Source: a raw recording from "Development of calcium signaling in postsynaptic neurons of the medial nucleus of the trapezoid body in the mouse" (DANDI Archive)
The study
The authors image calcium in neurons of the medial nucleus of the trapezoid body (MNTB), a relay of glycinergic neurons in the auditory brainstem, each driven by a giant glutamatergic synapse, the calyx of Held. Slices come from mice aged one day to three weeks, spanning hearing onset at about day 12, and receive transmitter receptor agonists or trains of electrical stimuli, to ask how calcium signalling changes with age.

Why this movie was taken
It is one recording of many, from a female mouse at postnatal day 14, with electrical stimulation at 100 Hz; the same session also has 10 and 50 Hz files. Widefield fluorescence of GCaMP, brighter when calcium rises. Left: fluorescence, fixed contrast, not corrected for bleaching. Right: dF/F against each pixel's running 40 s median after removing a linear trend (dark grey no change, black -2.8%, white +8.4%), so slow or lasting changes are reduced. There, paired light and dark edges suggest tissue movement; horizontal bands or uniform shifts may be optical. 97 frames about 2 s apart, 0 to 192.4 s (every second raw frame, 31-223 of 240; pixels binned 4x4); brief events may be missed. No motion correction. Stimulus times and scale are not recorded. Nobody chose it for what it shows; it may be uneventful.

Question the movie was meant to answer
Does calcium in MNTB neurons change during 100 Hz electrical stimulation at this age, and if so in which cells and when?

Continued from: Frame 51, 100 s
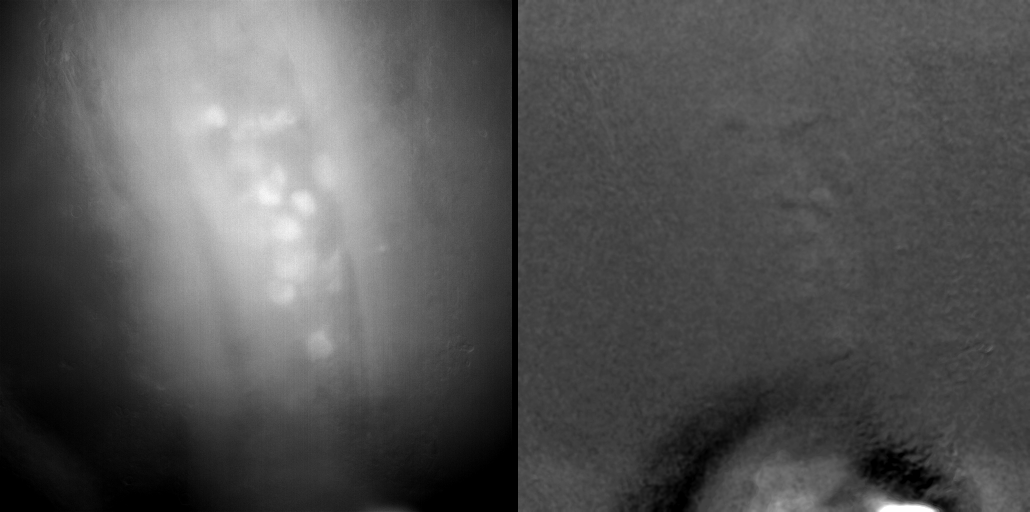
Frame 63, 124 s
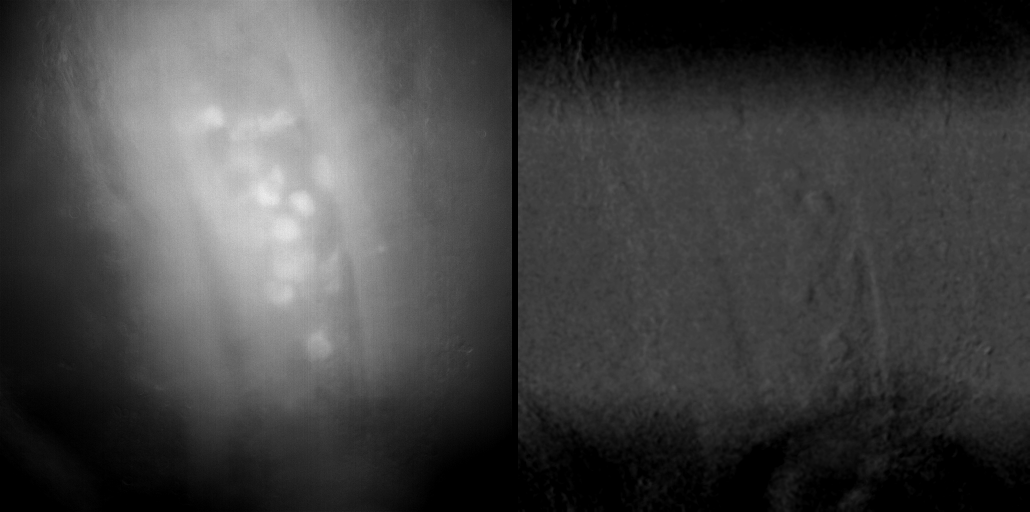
The MNTB neurons reach the top of their joint brightening at about 104 to 106 s, then return. By then most somata are about 2 to 4% brighter than their fading trend, and the margin over their surroundings is about 5 to 11% larger; it halves by about 112 s and is level again by about 122 s. The increase fills the somata once slice movement is allowed for, although the uncorrected map overlays it with shifting edges and, at 108 to 112 s, a dark centre in one central cell. A rise over more than 10 s and a fall over about 15 s would suit calcium accumulating and then being extruded under GCaMP's slow decay. It isn't specific to neurons, however: cell-free tissue gains about 2%, and the cleft and fibre-like tissue gain contrast on the same schedule. Shared neuropil calcium could contribute, but so could a slow change in focus or light path, and the movie cannot separate them.

At 124 s edges on the cleft and a neighbouring soma are roughly opposite to those at 104 s, so the slice has probably shifted back, away from the cleft side. The bands beyond the somata are again probably optical. The bright patch at the slice margin shrinks and is lost by about 112 s, which fits an object withdrawing, though the tissue there stays dimmer than before.

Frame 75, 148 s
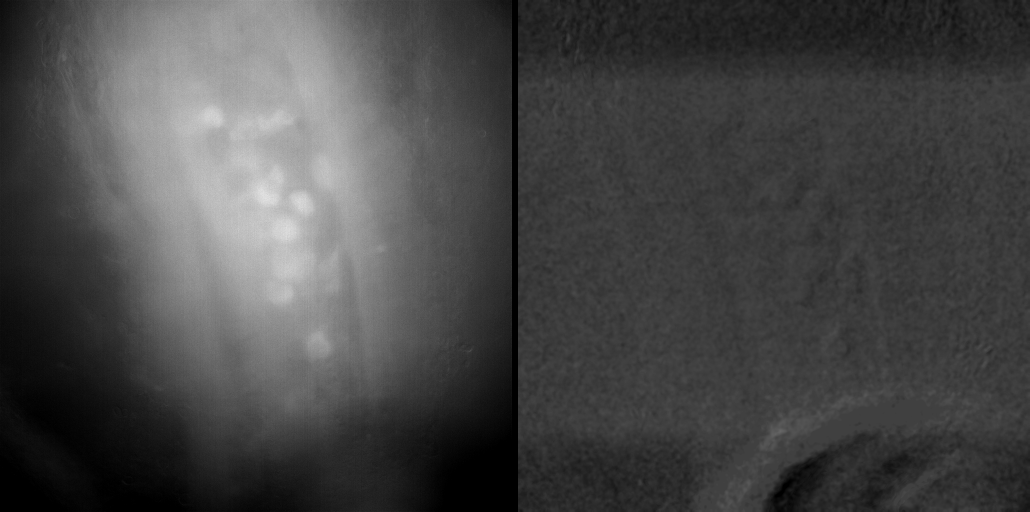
The MNTB neurons show no new calcium load from 124 to 148 s. The edges at 124 s are gone by 128 s, and central somata are left flat with no afterglow, so the slice had probably shifted and settled. At 140 s the lowest soma gains a faint light streak along its lower rim, weak at 144 s and lost by 148 s. A driven soma should fill throughout, and the cleft gains edges at 140 s too, so slight movement is likelier than calcium entry. The mixed relief on several somata at 148 s is similarly incomplete.

The arc beyond the lowest soma now has a featureless part that creeps toward the slice margin. Raw light there climbs by about 3% over this interval, so that tissue simply matches its own running baseline; the shading that fell on it by 96 s is slowly lifting, as expected if an out-of-focus object is drawing away. Raw somatic brightness goes on fading by about 2%, like the tissue around it, giving no hint of a slow rise hidden by the running baseline.

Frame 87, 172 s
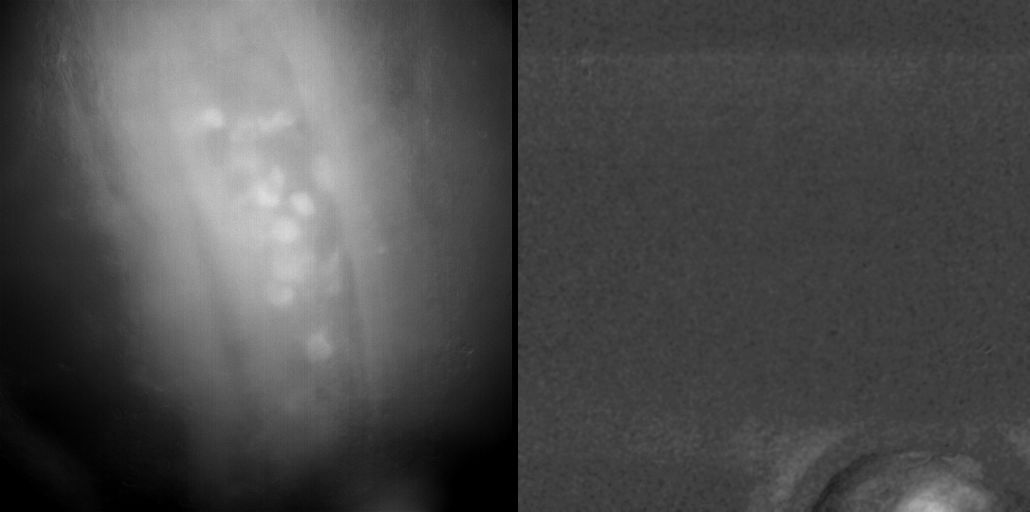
The MNTB neurons show no new calcium load between 148 and 172 s; what acts on them is probably another shift of their slice. Relief on the somata strengthens from 152 to 160 s, when several are lighter above and darker below, and fibre-like and cell-free tissue gains similar texture. The slice then slides back down by 168 s; the relief is weak by 164 to 168 s and gone at 172 s, leaving no filled somata or afterglow. A driven neuron should instead fill with calcium, then dim as extrusion and GCaMP's decay proceed. The central somata's raw brightness simply continues its slow fading through the strong dark bands at 164 to 168 s, so these are probably optical, not calcium loss.

Beyond the lowest soma, the textureless zone has gone by 152 s, and by 172 s a diffuse glow at the slice margin is visible in raw fluorescence too. An out-of-focus object returning toward the tissue is plausible, with no known link to stimulation.

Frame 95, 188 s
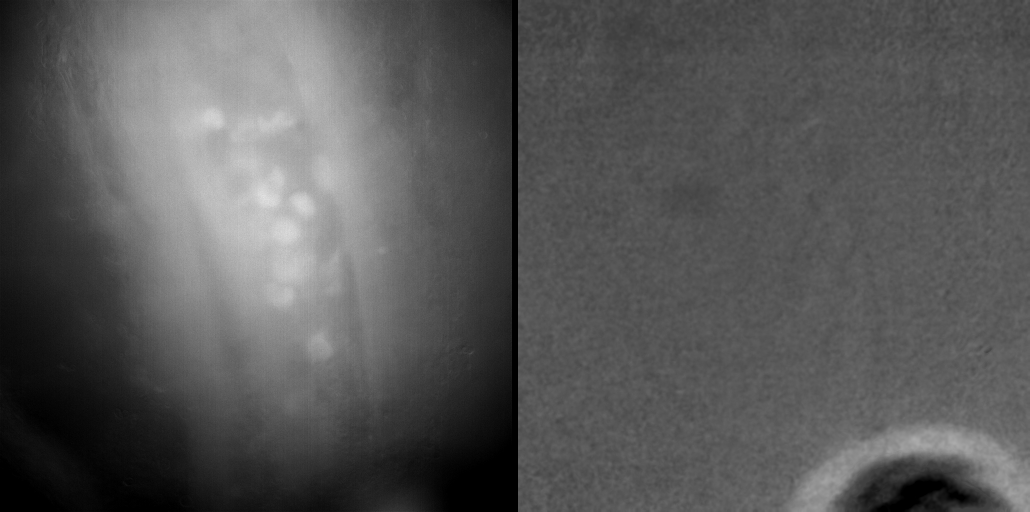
The MNTB neurons show no new calcium load as the recording nears its end. The dF/F map lightens almost everywhere at 188 s, but the somata gain about 1.5%, barely more than the 1.2% or so of cell-free tissue. Even a 100 Hz train engaging many calyces should make filled neurons stand out from such tissue, so this lift is probably optical. A small rise common to cells and neuropil could hide beneath it. Faint edges on the central somata and cleft at 184 to 188 s suggest slight movement again. A soft dark smudge appears beside the strip at 188 s, in the same step as the lift, and matches no distinct soma.

Beyond the lowest soma, the bright core seen through 182 s has turned dark by 184 s, while the rim around it brightens slightly by 186 s. Light moving from centre to rim fits an out-of-focus object shifting or defocusing better than a calcium wave, since the rim advances little and contains no cell shapes. Its link to stimulation, if any, remains unknown.

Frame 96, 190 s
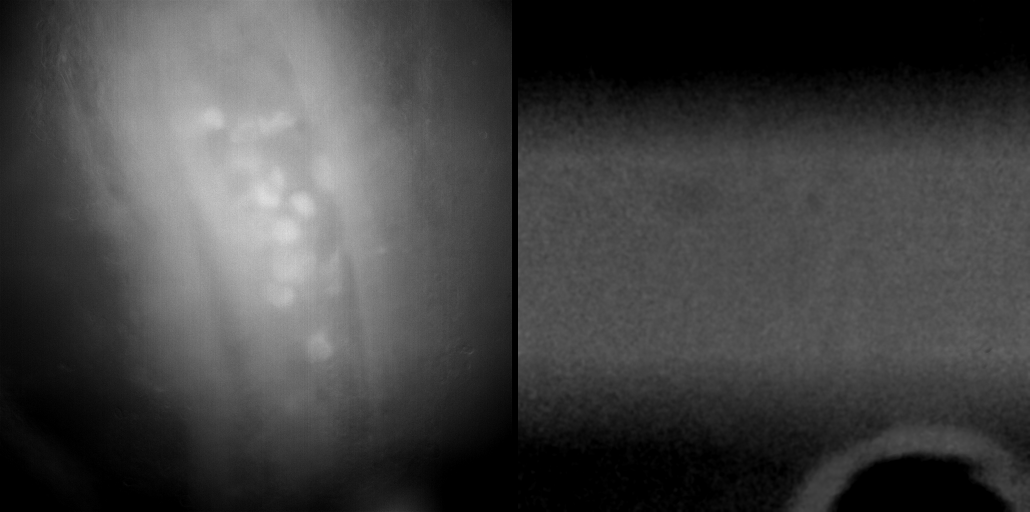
The MNTB neurons show no new calcium load as the recording closes. The central somata lie in the middle zone, which stays about as light as at 188 s, and none fills or stands out from the cell-free tissue around it. One central soma keeps a small, faint dark spot across both frames, as does the smudge beside the strip. The spot could be a leftover of slight movement or a tiny fall in that cell's calcium, but it is close to the noise and isn't the rise that a 100 Hz train should cause.

The uppermost somata darken with the tissue around them as the dark bands return, so their dimming is probably optical and not calcium extrusion. Beyond the lowest soma, the arc's core is blacker and its rim dimmer, but the band overlies both. With the outline almost fixed, this need not mean that the object moved further.

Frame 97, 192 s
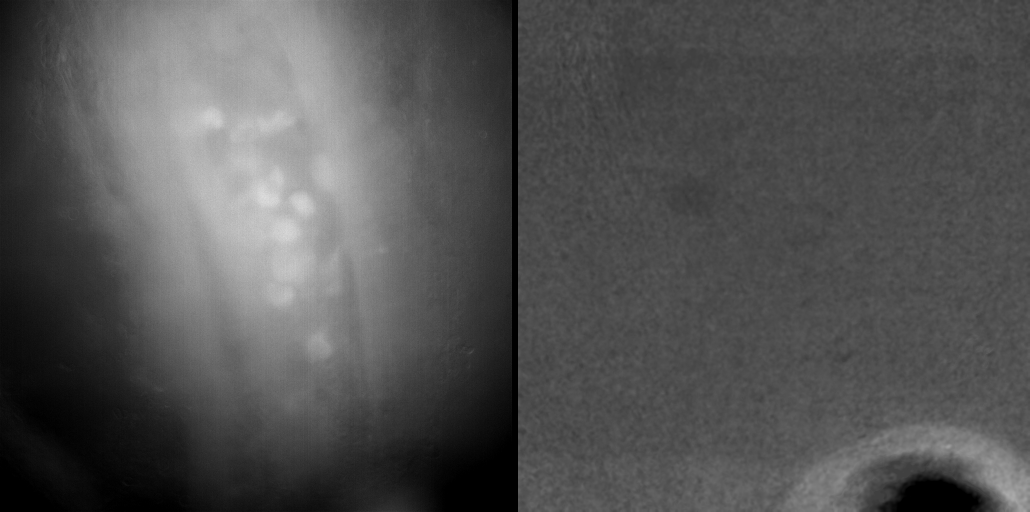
The MNTB neurons end the recording without a new calcium load. The dark bands vanish within 2 s, and the uppermost somata they covered return to the level of the surrounding tissue with no filled outline or afterglow. Such a uniform recovery supports the optical reading, since calcium handling would differ between neurons and cell-free tissue. The spot on one central soma has largely faded, so it was probably noise or movement. Only a small dark edge remains at the lowest soma's lower rim, with faint relief in distant fibre-like tissue, again fitting slight movement. Beyond that soma, the arc's rim brightens and its dark core shrinks, as expected if the band had dimmed both.

Across these sampled frames, the one candidate response is the joint brightening that peaked at about 104 s. It filled the somata but was shared with neuropil, and cell-free structures gained contrast too, so it may be calcium driven by a 100 Hz train or a change in focus or light. Otherwise the neurons only fade. Without stimulus times or a positive control, the movie cannot choose between these.

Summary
MNTB principal neurons each receive a calyx of Held and turn its excitation into precisely timed glycinergic inhibition. During a 100 Hz train, calcium entering through voltage-gated channels and glutamate receptors should build up in the soma if it outpaces buffering and extrusion. About ten GCaMP-filled somata lie in a strip here. They brighten together once: the tissue turns upward from about 82 s, the somata pull ahead of it from about 92 s, peak at 104 to 106 s about 2 to 4% above trend, and are level again by about 122 s. The rise fills whole somata once movement is allowed for, but cell-free tissue gains about 2% as well, so calcium is possible and unproven. Other somatic signals, at 8 to 12, 24 to 26, 32, 42 to 44, 68 to 74, 84 to 90, 124, 140 and 148 to 164 s, are edges shared with fibre-like tissue and fit slice movement. Broad bands crossed cells and cell-free tissue alike and are probably optical. Beyond the lowest soma, the light drops abruptly between 92 and 96 s as a bright patch enters, then slowly recovers, probably an out-of-focus object. Somata and glow fade throughout, the somata by about 13%, probably mostly through bleaching.

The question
The movie answers only partly. Nearly all visible somata take part in one slow candidate response, from about 92 to 122 s, with no clear order among them. For calcium, it fills the somata and rises and falls over times that accumulation, extrusion and GCaMP could explain. Against it, the cleft and fibre-like tissue gain contrast on the same schedule, and an object enters the field just then. Three other recordings from this dataset (two at day 14, one at day 21) also step up by about 2% at 92 to 96 s, in somata and surrounding tissue alike, and one lurches as it does. That timing hints at a shared event, perhaps the train, but a stimulus or light artefact would do the same. A further day 21 recording shows no such step. Outside that window no neuron shows a filled rise, which argues against a second large, sustained load but not against small or brief ones.

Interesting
The somata's gain over their surroundings outlasts the step at 92 s by more than 20 s, which the other recordings do not match. I am confident of the brightening and only weakly inclined toward calcium. Repeats with recorded stimulus times, glutamate receptor blockers and a calcium-insensitive reference dye would separate calcium from focus and light.

Somata differ persistently in baseline brightness, with several central cells much brighter than their neighbours. This could reflect GCaMP expression, depth, resting calcium or cell health. The difference is clear but its cause isn't; ratiometric imaging, or measuring each cell's minimum and maximum fluorescence, could separate these.

A soft dark smudge appears abruptly beside the strip at 188 s, together with a lift in light across the field, and persists at 192 s, matching no distinct soma. It could be falling calcium in a deeper cell, but debris or an optical change is likelier, and confidence is low. Confocal or two-photon stacks would show whether a cell lies there.

